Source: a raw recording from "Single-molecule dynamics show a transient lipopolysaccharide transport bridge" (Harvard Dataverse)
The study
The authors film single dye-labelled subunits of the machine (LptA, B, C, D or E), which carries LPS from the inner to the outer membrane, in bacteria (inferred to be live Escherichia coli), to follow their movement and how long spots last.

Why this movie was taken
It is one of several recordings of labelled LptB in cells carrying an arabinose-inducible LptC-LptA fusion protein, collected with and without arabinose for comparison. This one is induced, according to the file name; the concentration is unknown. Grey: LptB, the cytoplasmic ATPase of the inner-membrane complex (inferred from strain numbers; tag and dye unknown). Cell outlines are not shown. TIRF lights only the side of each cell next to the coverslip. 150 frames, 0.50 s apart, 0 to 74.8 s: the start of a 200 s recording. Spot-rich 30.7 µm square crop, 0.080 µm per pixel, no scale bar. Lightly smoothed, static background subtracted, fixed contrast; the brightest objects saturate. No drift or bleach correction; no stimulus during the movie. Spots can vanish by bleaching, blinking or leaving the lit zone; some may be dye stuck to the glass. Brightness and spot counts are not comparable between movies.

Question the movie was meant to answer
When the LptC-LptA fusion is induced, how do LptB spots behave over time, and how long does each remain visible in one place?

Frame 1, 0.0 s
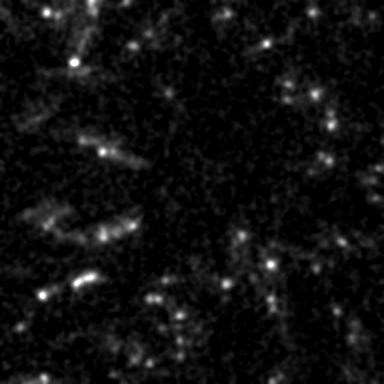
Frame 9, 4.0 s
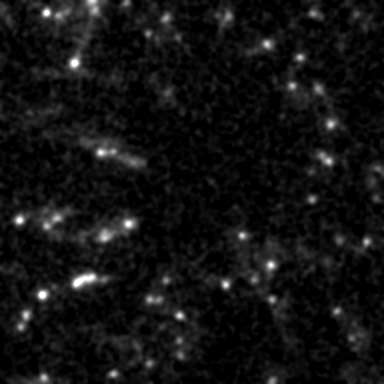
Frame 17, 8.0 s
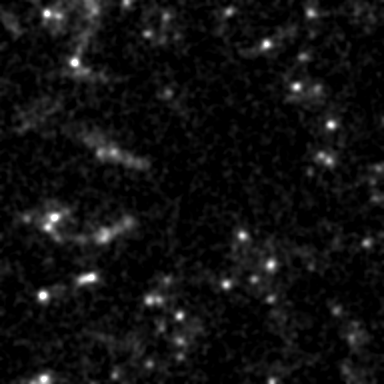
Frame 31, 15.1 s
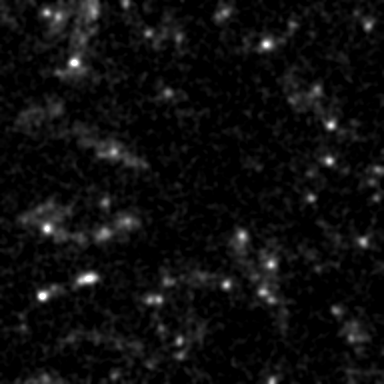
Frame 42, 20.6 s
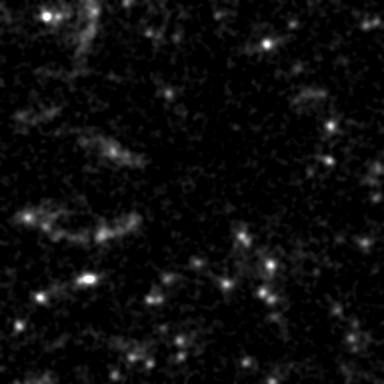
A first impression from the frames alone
Cells differ: some are rich in mobile LptB haze with few lasting spots, others show mostly fixed spots with little haze. Seen: the arc, the oblique pair and the top-left cell keep bright reshuffling haze throughout, whereas the right-half sites hold steady spots on weak haze. Established: induction from the arabinose promoter can be all-or-none between cells when inducer is limiting and uptake is native. Inference: the field may mix cells with much and little LptC-LptA fusion, so averaging would blur any effect on LptB. Uneven labelling, cell height above the glass, or stuck dye could also do this.

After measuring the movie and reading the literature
Bacteria differ in brightness, also without the inducer
Bacteria in the movie do differ in how brightly their labelled transport protein glows, but the brighter ones do not hold fewer lasting spots, and both uninduced movies opened show a similar spread, so nothing here shows that only some cells switched on the extra fusion protein.

LptB is the ATPase of the inner-membrane LPS pump. The first reader saw some bacteria glowing with shifting haze and others with fixed spots, and suggested that only some had switched on the LptC-LptA fusion. The test that would settle this, a fusion reporter, does not exist in these data; nor do cell outlines or a dye-only control.

The cells do differ. Among 27 single-cell-sized objects, haze has a CV of 0.43, and the arc and top-left cells are among the brightest. Held spots make up a smaller share of signal there (0.06-0.08) than at the lower right (0.21). That part stands.

The contrast as described does not. The arc has 11 lasting sites, 0.53 per square micrometre, against 9 sites and 0.33 at the lower right; both halves have 16 sites occupied for 30 s or more. Across 43 objects, haze and held share are unrelated (rho 0.02). What differs by eye and by count is occupancy: 7 of 9 lower-right sites last 56-75 s, 0 of 11 in the arc. Yet the oblique pair and top-left cell each have a site of over 67 s, so left versus right is not a clean divide. Ten of 14 measurable long-lived spots keep constant brightness while haze bleaches by about 40%; stably bound protein, or aggregates attached to cells, could both do this.

My first pass overstated two things. It split blinking sites into several tracks and let glare from bright spots into the haze. Corrected, the positive haze-held relation is significant only in the main movie (0.32, p=0.037), not in the other five, and the main-movie excess in spot unevenness is no longer significant (p=0.073). One uninduced movie remains uneven (p=0.013). Power is low, so moderate differences between cells remain possible.

The control speaks against induction: 2 of 2 uninduced movies (CV 0.39, 0.47) have a spread like the four induced ones (0.36-0.57). Brief detections are commoner on the left, but frame-to-frame variance is equal on both sides, and I could not prove that the haze is mobile protein.

I conclude that cells differ in total LptB signal for ordinary reasons, untested individually: labelling, protein amount, height or overlap. All-or-none arabinose switching is published (PMC3935871), as is variable dye-dependent detection (PMC6536506). The source paper could not be opened.

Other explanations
1. All-or-none arabinose induction altering LptB (first reader): about 5%. For: established at low inducer (PMC3935871). Against: 2 of 2 uninduced movies show a similar spread; log-haze prefers one Gaussian in 4 of 4 induced movies and two in 2 of 2 uninduced (uncorrected haze, clumps included, so weak). Decisive test (fusion reporter) cannot be run.
2. Dye on bare glass as main source of fixed spots: about 3%. Against: main movie 86 sites on cells, 10 off; 0 of 19 tracks of 50 s or more off cells; density on cells 12-51 times higher in 6 of 6 movies. For: some exist in each movie.
3. Aggregates or dye attached to cells, several dyes per spot: about 12% for the long-lived lower-right sites. For: 10 of 14 measurable spots of 60 s or more in the main movie keep last/first brightness 0.95-1.11 (exceptions 0.29, 0.48, 1.44, 1.93), while haze falls to 0.53-0.63. Photostable single dyes that stay bound would look alike.
4. Cell height or overlap in TIRF: part of the best explanation. Edge sharpness, a crude proxy, shows no link to leftover short-spot density (rho 0.08, p=0.58).
5. Detection bias: about 10% as main cause. Glare and track splitting did distort my own first pass.
6. Haze is autofluorescence or out-of-focus light: not excluded. Its variance/mean is no greater than background (2.57-3.16 vs 3.27), lag-1 correlation 0.017-0.035 in the main movie. Visible motion of short spots speaks for some mobile LptB.

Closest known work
Nearest: PMC3935871 (opened at passages): all-or-none, variably timed arabinose switching in E. coli at sub-saturating inducer, homogeneous at high inducer. Same: the proposed mechanism. Differs: ara reporter, no LptB. Nothing new is left here, since this movie does not show that mechanism.
PMC6536506 (opened at passages): HaloTag counting in E. coli; detected molecules per cell vary (2 to 9 RecB) and depend on dye dose. Same: ordinary bright and dim cells. Differs: RecB; the tag here is unknown.
PMC3711423 (opened at passages): arabinose intake adds cell-to-cell diversity in RNA numbers. Differs: RNA counts, no membrane protein.
PMC10794137 (opened): LPS transporter; only reference-list passages were returned, not informative here.
PMC13742822 (opened, abstract only): Pseudomonas Lpt bridge structure; no live imaging.

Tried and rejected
Drift, repeats, saturation: not the cause. Illumination: empty background 4.31 left, 3.37 right, small. Haze-held anticorrelation: 0 of 6 movies. My own general positive correlation: withdrawn, partly glare. My arc count of 20 and the overdispersed track counts in the main movie: withdrawn, track splitting. Haze bimodality as a sign of induction: only in uninduced movies, weak. Edge sharpness: no relation in the main movie. Excess temporal variance as proof of mobile haze: not found. Positive control by simulated mixtures: limited power. Held share depends on an assumed spot size.
Processing: static background subtraction and clipping at zero can hide dim haze; the fixed contrast clips the brightest spots; the spot-rich crop favours bright cells and clumps, so proportions do not describe the culture. These could change the size of the spread but do not create rod-shaped haze that is seen in single frames. Only 75 of 200 s are available, so occupancies of 75 s are lower bounds.

